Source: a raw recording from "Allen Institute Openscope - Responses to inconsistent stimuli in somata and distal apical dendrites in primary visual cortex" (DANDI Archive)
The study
Mice were habituated over several days to visual sequences with consistent features; inconsistent events were then introduced over imaging sessions. Pyramidal neurons of primary visual cortex were imaged in one of four planes per mouse (cell bodies or distal apical dendrites, layer 2/3 or layer 5) to ask how each responds to pattern-violating stimuli and how this changes with experience. The deposit holds 50 sessions from 13 mice.

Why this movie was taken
It is one excerpt from that collection, not chosen for what it shows. Awake head-fixed male mouse 408021 (Cux2-CreERT2;Camk2a-tTA;Ai93, 100 days old), session 3 of 3; layer 2/3 cell bodies, 175 µm deep. Single grey panel: GCaMP6f, brighter when calcium rises with activity. Squares flow leftward (temporal to nasal) at 50 degrees/s throughout; from 19.4 to 22.4 s, 25% of them reverse. Recorded running velocity is 0 cm/s throughout; 2 s mean pupil diameter is 0.38-0.50 mm. The clip has 160 frames over 47.58 s, about 0.3 s apart, each averaging 9 raw frames (30 Hz), so fast transients are blurred. Pixels 0.781 µm, field about 390 µm wide. Motion-corrected by the authors, lightly smoothed, fixed contrast, gamma 0.8; bleaching uncorrected; may be rotated or mirrored.

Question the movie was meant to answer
Which cell bodies change fluorescence, when, and is any change related in time to the inconsistent flow?

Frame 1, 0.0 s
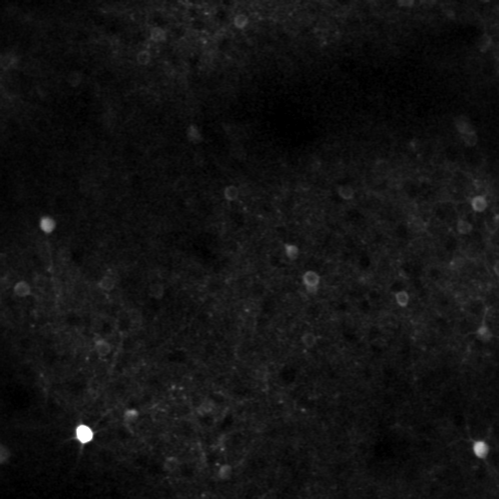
These are layer 2/3 pyramidal neurons of primary visual cortex, which combine thalamocortical drive relayed largely through layer 4 with recurrent, inhibitory and top-down input. When they spike, voltage-gated channels admit calcium, which GCaMP6f reports as brighter fluorescence that fades over a few hundred milliseconds or more. The experiment asks whether reversing a quarter of the leftward-flowing squares, from 19.4 s, recruits cells tuned to the opposite direction or cells that signal a mismatch with learned flow; either could produce a response.

For now the flow is consistent, the mouse is still, and the population looks sparsely active, as is usual for this layer. Most visible somata are faint rings, because the indicator stays in the cytoplasm and leaves the nucleus dark. Fine processes and puncta between them are neuropil, and the small dark discs are probably unlabelled or very dim cells. The broad dark region probably lies beneath a surface vessel that absorbs light, so silence there would mean little.

Three somata, two at the lower sides and one further up, stand out as bright and filled, and the brightest shows its proximal dendrites. They may be firing, or may simply hold much indicator, including in the nucleus; one frame cannot separate these, so later changes within each cell are the test.

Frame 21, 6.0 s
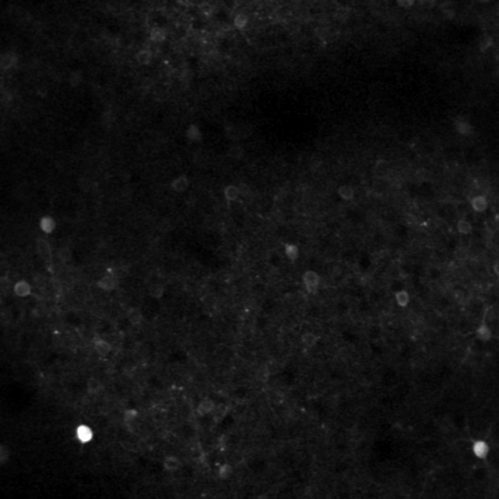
The network is firing sparsely and out of step under unchanged flow, as separate cells burst at different moments. The brightest lower-left neuron answers the earlier question: its soma loses about half its signal over 4 s, with a small rise at 3.3 s, then saturates within one sample at 4.8 s with its long dendrites lit, so it was active at the start and fired again. Back-propagating spikes probably opened dendritic calcium channels; by 6.0 s the dendrites have faded while the soma stays bright, as expected if thin processes clear calcium faster.

Its close neighbour fires from 1.2 s, stays bright to about 2.1 s and is back down by 3.0 s; it rises again at 4.2 s, just before the first cell. The ring-shaped cell at the left edge rises at 3.0 and 3.9 s and declines slowly, while a central cell dims after the start. Isolated puncta also flicker, perhaps boutons or spines.

Of the other two bright somata, the lower-right one stays steady, which favours high resting indicator. The one further up on the left loses about half its signal over the first 4 s, so it had probably been firing. With no reversal yet, these events set the spontaneous or flow-driven background that any later response must exceed.

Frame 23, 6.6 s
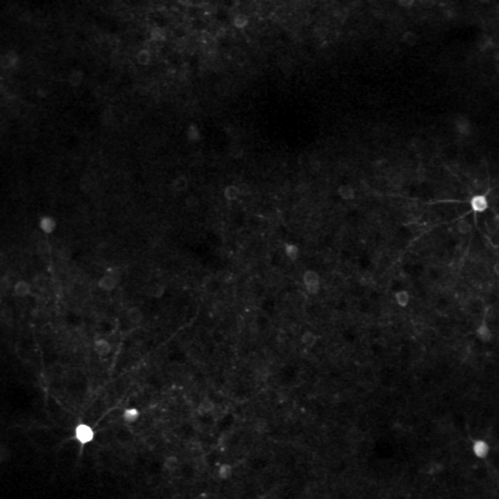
A ring-shaped neuron near the right edge has just fired, probably a burst of several spikes. It is still faint at 6.3 s, yet by 6.6 s its cytoplasm is bright around a darker nucleus and dendrites are lit up to roughly 90 µm away. Soma and branches brighten within one sample, consistent with back-propagating spikes, which travel in milliseconds, opening calcium channels along the arbor. The flat spread of branches suggests basal or oblique dendrites lying in this plane.

The lower-left neuron fires again: dendrites that had faded at 6.0 s reappear by 6.3 s and are clearer at 6.6 s. Its neighbour rises alongside, although it earlier flashed alone. Shared input or a connection could align them, but one overlap may be chance. A process near the bright lower-right cell lights only at 6.3 s, perhaps a dendrite of a cell outside the plane.

The left-edge ring cell keeps dimming, so activity remains cell-specific under unchanged flow, well before any reversal.

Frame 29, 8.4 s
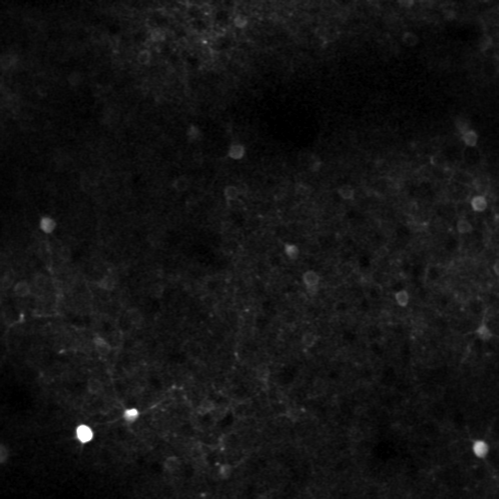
Separate neurons keep taking turns to burst under unchanged flow. The right-edge ring cell's burst ends: its dendrites are mostly gone 0.3 s after the peak, while its soma loses most of its signal over the next 0.6 s. The soma then rises again at 7.8 s and eases by 8.4 s, a second, weaker burst rather than one slow decay. Thin branches probably extrude calcium faster because of their high surface-to-volume ratio.

Another neuron at the right edge flashes at 7.2 s with a process lit, then falls by 7.5 s. The lower-left neuron's dendrites fade, relight at 7.2-7.5 s and fade again, suggesting repeated bursts that its saturated soma hides. At 8.4 s its neighbour brightens with its own processes while those dendrites stay dim, which weakens the case for tight coupling.

Two more somata below the dark region then appear, one from 8.1 s and one at 8.4 s. Branches without a visible soma light in the centre at 8.1 s and at the left at 8.4 s, probably dendrites of out-of-plane cells.

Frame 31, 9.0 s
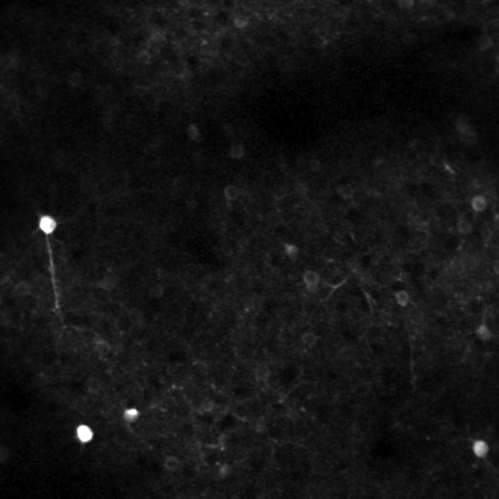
A left-side neuron now fires strongly, probably a high-frequency burst. Between 8.4 and 8.7 s its dim soma brightens sharply around an off-centre dark nucleus, and a dendrite lights for about 75 µm to a branch point, with thinner branches on the opposite side. By 9.0 s those thin branches have faded while the thick dendrite and soma remain bright. This again fits faster clearance in fine processes, though continued spiking could help sustain the rest. The nucleus also brightens, with a lag.

This burst leaves the horizontal branch seen at 8.4 s dark, so that branch probably belongs to another cell. The lower-left neighbour's dendrites fade while its soma stays bright, and the two somata below the dark region lose most of their brief rise.

Right of centre, branches converging on a point without a bright soma emerge at 8.7 s and strengthen by 9.0 s, probably dendrites of a cell just outside the plane. Under unchanged flow, strong bursts remain confined to individual cells.

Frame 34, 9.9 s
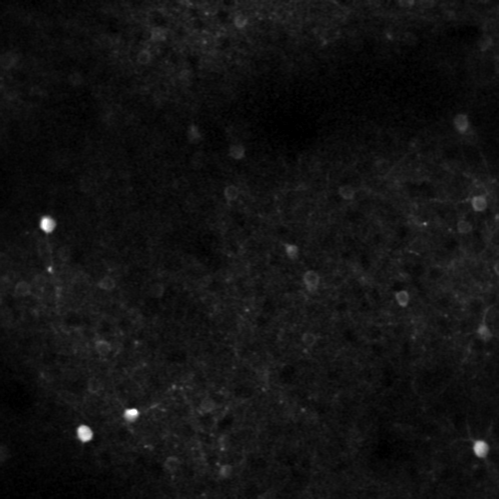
The left-side neuron's burst is ending: its thick dendrite dims by 9.3 s and is nearly gone by 9.6 s, while its soma is still bright and fading only slowly. That drop suggests spiking has stopped or slowed, with the branch clearing calcium first. A punctum then lights beside the fading dendrite, about 35 µm from the soma, at 9.6 s and persists at 9.9 s. It could be a spine receiving synaptic input or a bouton of a passing axon.

The lower-left pair separates again: the brightest soma dims, while its neighbour's dendrites light at 9.6 s and partly fade. One of the somata below the dark region fires again, more strongly, at 9.3-9.6 s.

The bright lower-right cell shows thin dendrites but neither they nor its soma brighten, so high resting indicator remains the better explanation. The right-edge ring cell fires again at 9.3 s and its branches relight. A soma above it brightens at 9.9 s to about twice its earlier level while its neighbours do not, so firing is likelier than focus drift. The right-of-centre branches collapse by 9.3 s, so theirs was a brief event. Flow is still unchanged.

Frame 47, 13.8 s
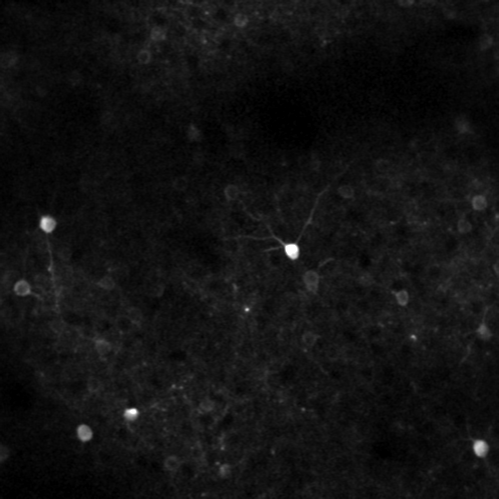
The network passes through a quieter spell and then several cells fire close together, still under unchanged flow and over 5 s before the reversal. Between 13.2 and 13.8 s a central neuron jumps from dim to saturated, with dendrites lit up to about 85 µm from its soma, probably by back-propagating spikes in a strong burst.

By 13.8 s the left-side neuron's thick dendrite has also relit, after its soma had mostly been fading since 9 s. The left-edge ring cell brightens with a short process, and two isolated puncta flare. Shared input or a brief shift in network excitability could align them, but one coincidence may be chance.

The lower-left pair diverges further. The brightest soma mostly decays, suggesting little spiking, while its neighbour dims by 12.0 s, recovers, and by 13.2 s has burst with several dendrites lit; these fade by 13.8 s.

The soma above the right-edge ring cell is dim again, so its brightening was brief.

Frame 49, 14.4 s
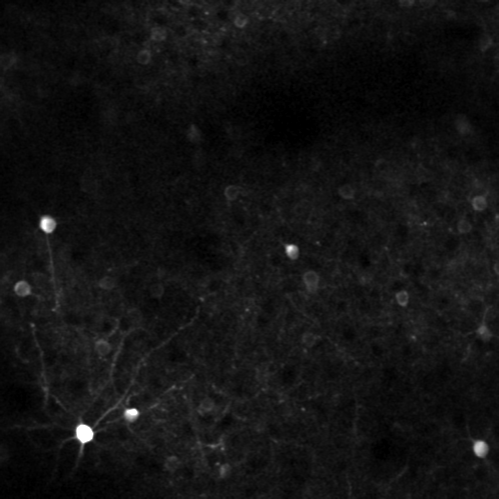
The lower-left neuron now fires its strongest burst of this stretch, after several seconds of mostly decaying. Its soma jumps by 14.1 s, when the nucleus is still slightly darker than the cytoplasm, and saturates by 14.4 s as dendrites light in several directions, one reaching about 140 µm away. Brightening over two samples suggests spiking continued for several hundred milliseconds, with calcium building up along the arbor.

The left-edge ring cell peaks at 14.1 s with a short process lit and then falls, a clear burst with no change in the flow. The central neuron's burst has ended: nearly all its dendrites are dark by 14.1 s and its soma dims quickly. These bursts therefore follow one another, which weakens the idea of a single shared event at 13.8 s. The left-side neuron keeps its thick dendrite lit, probably through continued spiking.

The lower-left cell's branches run past its bright neighbour, so some processes assigned to either cell earlier may be misattributed. The branch beyond the neighbour was already visible before this burst, favouring the neighbour as its owner. Flow remains unchanged, so even such a strong burst needs no reversal.

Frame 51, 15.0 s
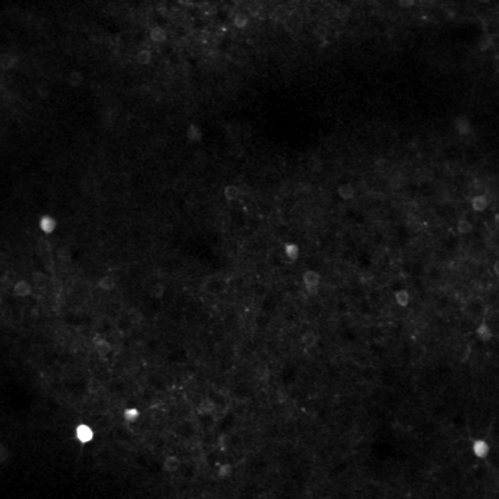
The lower-left neuron's burst is over, or has slowed sharply, and pumps and exchangers are probably now removing calcium from its arbor. By 14.7 s nearly all its long branches, including the one reaching about 140 µm, are dark, and only short stretches near the soma remain; by 15.0 s these too have almost gone. The thin distal processes therefore clear before the thicker proximal ones, while the soma stays saturated and cannot show whether its calcium has begun to fall.

The branch beyond its neighbour outlasts this collapse and remains faintly beaded at 15.0 s, further evidence that it belongs to the neighbour. The left-side neuron's thick dendrite also dims in steps and its soma follows, so its firing has slowed or paused. The left-edge ring cell and central neuron decline as well.

The bright lower-right cell and its fine processes do not change, as expected of a cell with much resting indicator and little firing. The field is otherwise returning toward quiet about 4 s before the reversal.

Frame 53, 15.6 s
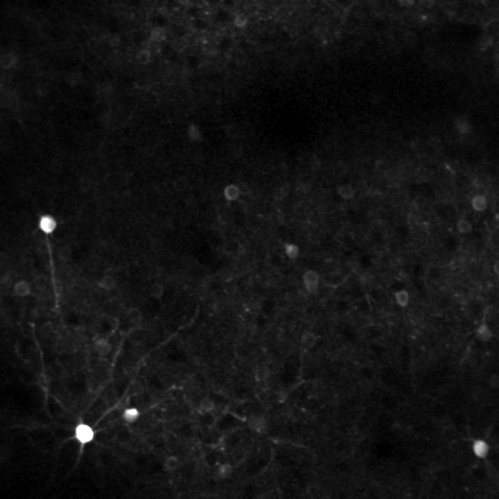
The lull is brief: several neurons fire again within 0.6 s, still almost 4 s before the reversal. The left-side neuron restarts first, its thick dendrite relighting by 15.3 s and strengthening by 15.6 s as its soma brightens, so its firing had only paused. A ring-shaped cell above the centre also rises in two steps, probably with a few more spikes.

The lower-left neuron follows. Its long branches are still dark at 15.3 s, yet by 15.6 s they are lit on several sides of the soma, one out to about 130 µm. Such simultaneous lighting favours back-propagating spikes over separate local dendritic events. It again fires just after the left-side neuron, as around 14 s; two repeats could reflect shared drive or chance.

Below centre, branches appear around a faint, blurred soma, probably a cell mostly outside the plane. The central neuron keeps dimming, so this activation is selective.

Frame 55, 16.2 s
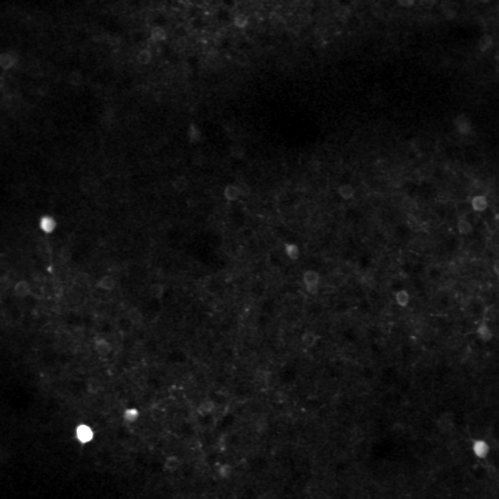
The brief group of bursts is over, and calcium is clearing from most of the cells that took part, still more than 3 s before the reversal. The lower-left neuron's long branches are mostly dark by 15.9 s, leaving proximal stubs that also fade by 16.2 s, so it probably fired only one short burst. The branches below centre and the ring-shaped cell above centre drop over the same interval.

The left-side neuron's thick dendrite dims too, but a punctum about 35 µm from its soma strengthens at 16.2 s. It matches the position of the one seen at 9.6-9.9 s, which suggests the same fixed structure. Because it brightens while the shaft darkens, slow clearance of burst calcium cannot easily explain it; local synaptic entry into a spine or firing of a passing bouton is more likely.

A ring-shaped cell near the right edge rises with short processes at 15.9 s, then dims slightly, and a soma at the upper-left edge brightens modestly, so sparse firing continues elsewhere.

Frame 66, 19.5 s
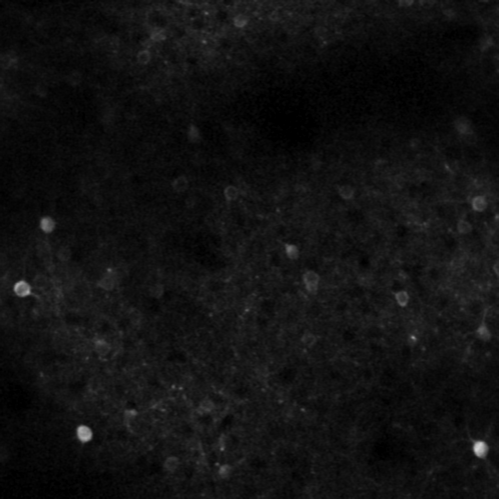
A ring-shaped neuron near the left edge, active earlier around 3-4 and 14 s, fires just as the reversal arrives, but its burst begins first. It is dim at 18.9 s; by 19.2 s its cytoplasm is bright, with a short process, a thin looping branch and a diagonal branch lit. At 19.5 s the soma reaches its peak while these thinner branches already fade. The spikes therefore started before 19.4 s, leaving no time for a synaptic delay after the reversal, and the peak is no larger than its burst at 14.1 s. The coincidence with onset looks accidental.

Before onset, the lower-left neuron decays out of saturation, suggesting little spiking, while its neighbour fires briefly near 18.6 s. A punctum above a dim left-side soma flares at 17.4 and 18.9 s with thin branches extending from it; a diagonal process roughly 90 µm away lights both times, suggesting one out-of-plane neuron. The punctum 35 µm from the left-side neuron relights at 18.3 s as that soma fades, strengthening the case for a local source. The lower-right cell remains steady.

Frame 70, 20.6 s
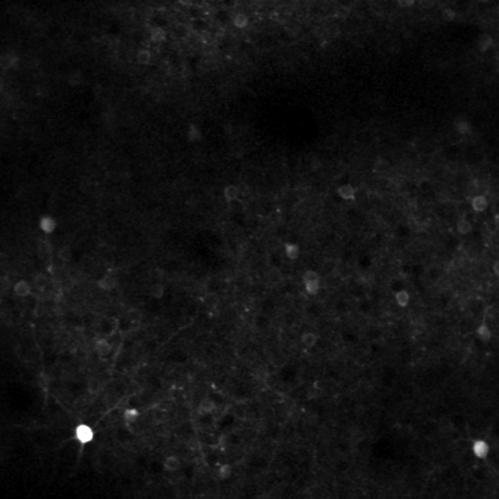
Several cells fire within about a second of the reversal, each at its own time. The earliest is the lower of two touching central somata: it rises at 19.8 s, about 0.4 s after onset, with a short process lit, peaks near 20.3 s at more than twice its baseline and then eases. A ring-shaped soma right of centre brightens at 20.6 s. Neither had clearly risen earlier in the movie, so both are candidates for a response to the reversed squares, though one trial cannot separate this from chance.

The lower-left neuron starts at 20.0 s and rises modestly to 20.3 s, then saturates at 20.6 s as dendrites light on several sides, the longest again reaching about 140 µm. This sequence suggests a few spikes followed by a higher-frequency burst. Its neighbour joins only at 20.3 s and more weakly, so it does not lead. Similar bursts of the lower-left neuron at 14.1 and 15.6 s came under consistent flow, which makes it a weaker candidate.

The left-edge ring cell is back near baseline by 20.3 s and stays dim. Activity therefore remains sparse, with no population-wide surge.

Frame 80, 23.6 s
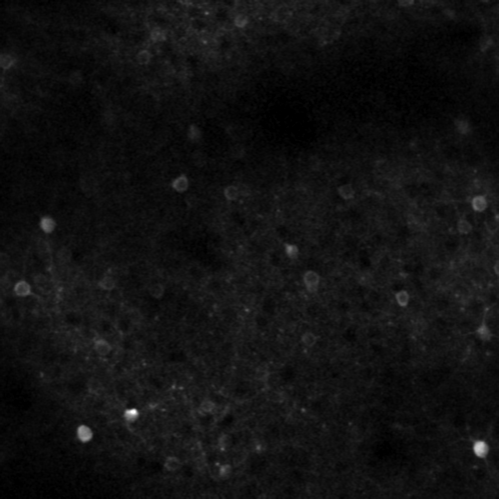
Firing shifts from the lower-left neuron to its neighbour as the reversal ends at 22.4 s. The first neuron's dendrites are dark by 21.2 s and its soma decays through 23.6 s, so its burst was brief although the reversed squares kept moving.

The neighbour loses its signal by 21.5 s, starts recovering at 21.8 s, then jumps in the 22.4 s sample with processes lit; at 23.0 s dendrites on both sides are brighter still. They light while the first neuron declines, which supports the neighbour owning the branch beyond it. Its recovery began before consistent flow returned, but its main burst falls in the sample that spans the switch, so timing alone cannot settle the cause; it also burst before any reversal.

Other cells respond late in the reversal, if at all. The right-of-centre ring soma peaks at 20.9 s and is down by 21.2 s. A blurred soma below the dark region appears only at 20.9 s and fades over about a second, and branches near the right edge, without a bright soma, light at 20.9-21.2 s. The left-edge ring cell rises only slightly at 21.2 s, and more at 23.6 s, under consistent flow; another ring-shaped soma below the dark region fires at 23.3 s. No population-wide change marks the reversal or its end.

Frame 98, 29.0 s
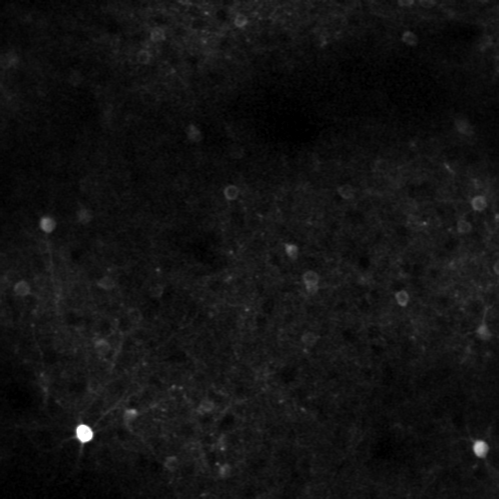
After the flow returns to consistent, cells keep bursting in turn, and the lower-left neuron fires strongly again, more than 5 s after the reversal ended. Its soma decays through 27.5 s, then from 27.8 s its cytoplasm brightens around a darker nucleus, with dendrites lit. The dendrites go dark at 28.4 s and relight at 28.7 s, so it fires two bursts; by 29.0 s the nucleus has filled, with nuclear calcium lagging, and branches extend roughly 90 µm or more.

The left-edge ring cell is low at 24.5 s, fires strongly at 25.1 s with a looping branch and short processes lit, falls by 26.3 s, then fires more strongly still at 27.5 s. Both peaks exceed the one near reversal onset, so that event looks unspecific. The neighbour switches off, on and off between 24.5 and 27.5 s, out of step with both. The central neuron brightens only briefly, at 23.9 s.

The punctum 35 µm from the left-side neuron relights at 28.1 s without a matching somatic flare, again favouring a local source. The soma below the dark region goes dark by 24.5 s, so its rise was brief.

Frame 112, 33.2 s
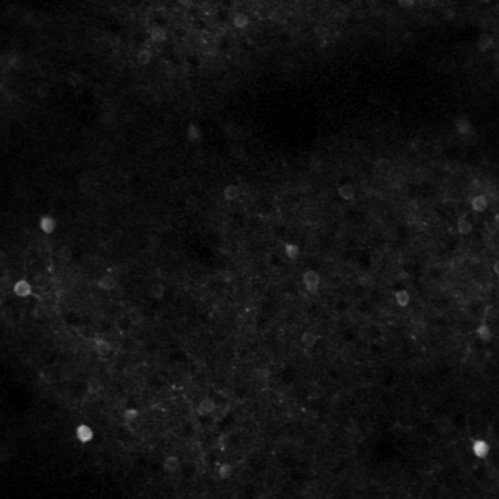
The left-edge ring cell fires another strong burst, at least 7 s after consistent flow returned, making any reversal-specific role still less likely. At 29.6 s its cytoplasm brightens sharply around a darker nucleus, with a thin looping branch and several short dendrites lit; all have faded by 30.5 s. It fires again from 33.2 s. A diagonal process ending near a dim soma about 75 µm away lights both times and is dark between, while that soma does not brighten, so the process is probably the ring cell's dendrite.

The lower-left neuron loses its dendritic signal by 29.6 s, recovers somatic brightness at 30.8 s, probably with a few more spikes, then declines. Its neighbour rises by 30.5 s, dips, peaks near 32.3 s and is dim by 33.2 s.

The left-side neuron fires at 31.4 s, lighting its thick dendrite, yet the punctum beside it lights only at 31.7 s, as the dendrite fades, and again at 32.9 s. A spine on that dendrite should also have received the back-propagating spikes, so a bouton or another cell's process becomes more likely. The lower central soma rises at 32.0-32.6 s. Near the right edge, the branches seen at 20.9 s flare again at 32.6 s, probably from an out-of-plane cell.

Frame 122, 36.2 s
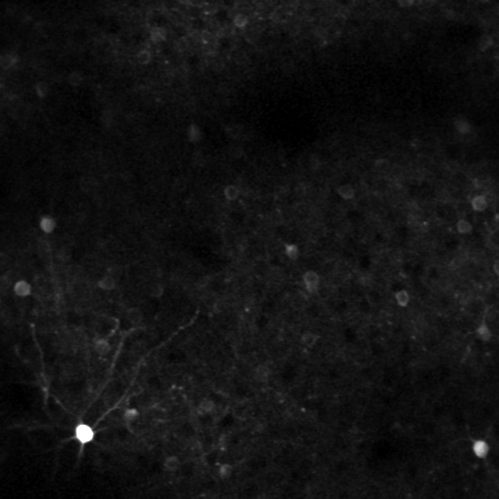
The lower-left neuron fires one of its strongest bursts more than 13 s after the reversal ended, confirming that it needs no reversed squares. Its soma declines through 35.6 s, then saturates by 36.2 s with branches lit on all sides, the longest reaching about 130 µm. This widespread brightening again favours back-propagating spikes opening dendritic calcium channels. Its neighbour brightens first, at 35.6 s, whereas near 20.3 s it followed, so no fixed order links them.

The bright lower-right cell fires clearly for the first time: its steady soma rises by about 40% between 33.8 and 34.4 s and several dendrites light around it, then fade within 0.3-0.6 s. Its earlier constancy therefore reflected silence on top of high resting indicator, not saturation.

The left-edge ring cell dims by 34.1 s, fires strongly from 34.7 s, peaks near 35.0 s and is dim again by 36.2 s. The diagonal process lights with it at 34.7-35.3 s and fades afterwards, further supporting its identity as this cell's dendrite. The lower central soma, one of those that rose soon after reversal onset, flashes at 33.8 s, so it too fires under consistent flow. Firing stays sparse and staggered.

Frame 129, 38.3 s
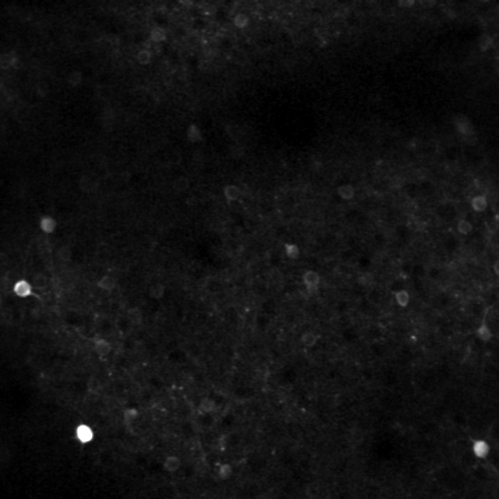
The lower-left neuron and the left-edge ring cell fire in alternation, each driven strongly enough to light dendrites, still under consistent flow about 14-16 s after the reversal ended. The lower-left neuron's long branches are almost all dark by 36.5 s, relight more faintly along the same paths at 37.4-37.7 s, and are dark again by 38.0 s. This probably reports a second, weaker burst, which its saturated soma largely hides.

The ring cell is dim at 36.5 s, fires at 36.8-37.1 s, subsides by 37.7 s and flares again at 38.0 s with short processes, staying bright at 38.3 s. The diagonal process near the dim soma follows it again, most clearly at 38.0-38.3 s, strengthening the case that it is this cell's dendrite. The alternation could reflect inhibition, but independent bursting is equally plausible.

The lower-left cell's neighbour stays bright at 36.5 s, dips, then peaks near 37.1 s with the branch beyond it lit. A punctum above a dim left-side soma flares at 36.5 s with a thin branch while that soma stays dim, so its source is probably another cell.

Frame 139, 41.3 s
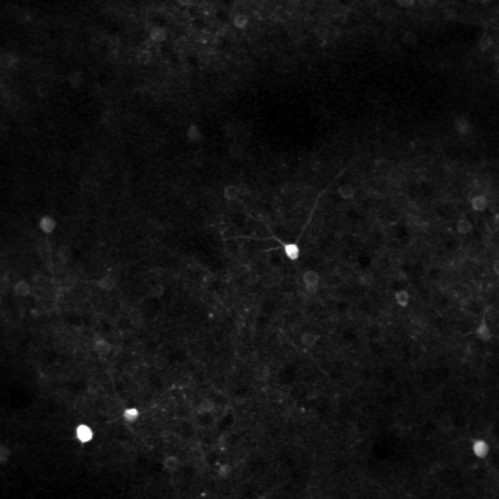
The central neuron fires a strong burst about 19 s after the reversal ended. It is still dim at 40.7 s, but by 41.3 s its soma is saturated, with several branches lit, the longest reaching about 90 µm. This is probably the cell that burst near 13.8 s, so both of its large events fall under consistent flow. Thick and thin branches are lit together, again fitting back-propagating spikes, and their persistence suggests the burst is recent or continuing.

The lower-left neuron lights its long branches at 38.9 s, loses most by 39.2 s and relights them more weakly at 40.4-40.7 s, so it probably fired two shorter bursts hidden by its saturated soma. Its neighbour rises by 38.9 s, strengthens by 39.8 s and stays bright, with processes visible on both sides at 41.3 s after the lower-left cell's branches have faded, suggesting its own repeated firing.

The left-edge ring cell dims by 38.9 s, recovers partly at 39.2 s, then falls quiet, ending its alternation with the lower-left neuron.

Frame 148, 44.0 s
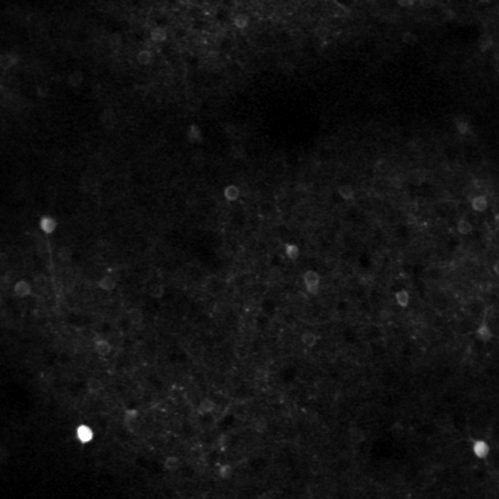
The central neuron's burst is over, so its branches at 41.3 s marked a brief event rather than continued firing: by 41.9 s they are dark, and its soma dims quickly, then slowly, as calcium is cleared.

The lower-left neuron briefly loses its saturated signal by 42.2 s, then fires again at 42.5 s, lighting several dendrites. These fade through 43.1 s and are gone by 43.7 s, while its soma stays saturated. Its neighbour dims, brightens partly at 42.5-43.1 s and is nearly quiet by 44.0 s. The left-edge ring cell rises only briefly near 42.5 s.

Activity then moves elsewhere. At 43.7 s the left-side neuron fires, its soma brightening as its thick dendrite lights for about 60 µm, probably by back-propagating spikes; the punctum beside that dendrite stays dark. The ring-shaped cell above the centre, last clearly active at 15.3-15.6 s, rises in the same sample. The punctum above the dim left-side soma relights at 44.0 s while that soma stays dim, again favouring another source. About 21 s after the reversal, bursts remain staggered and cell-specific.

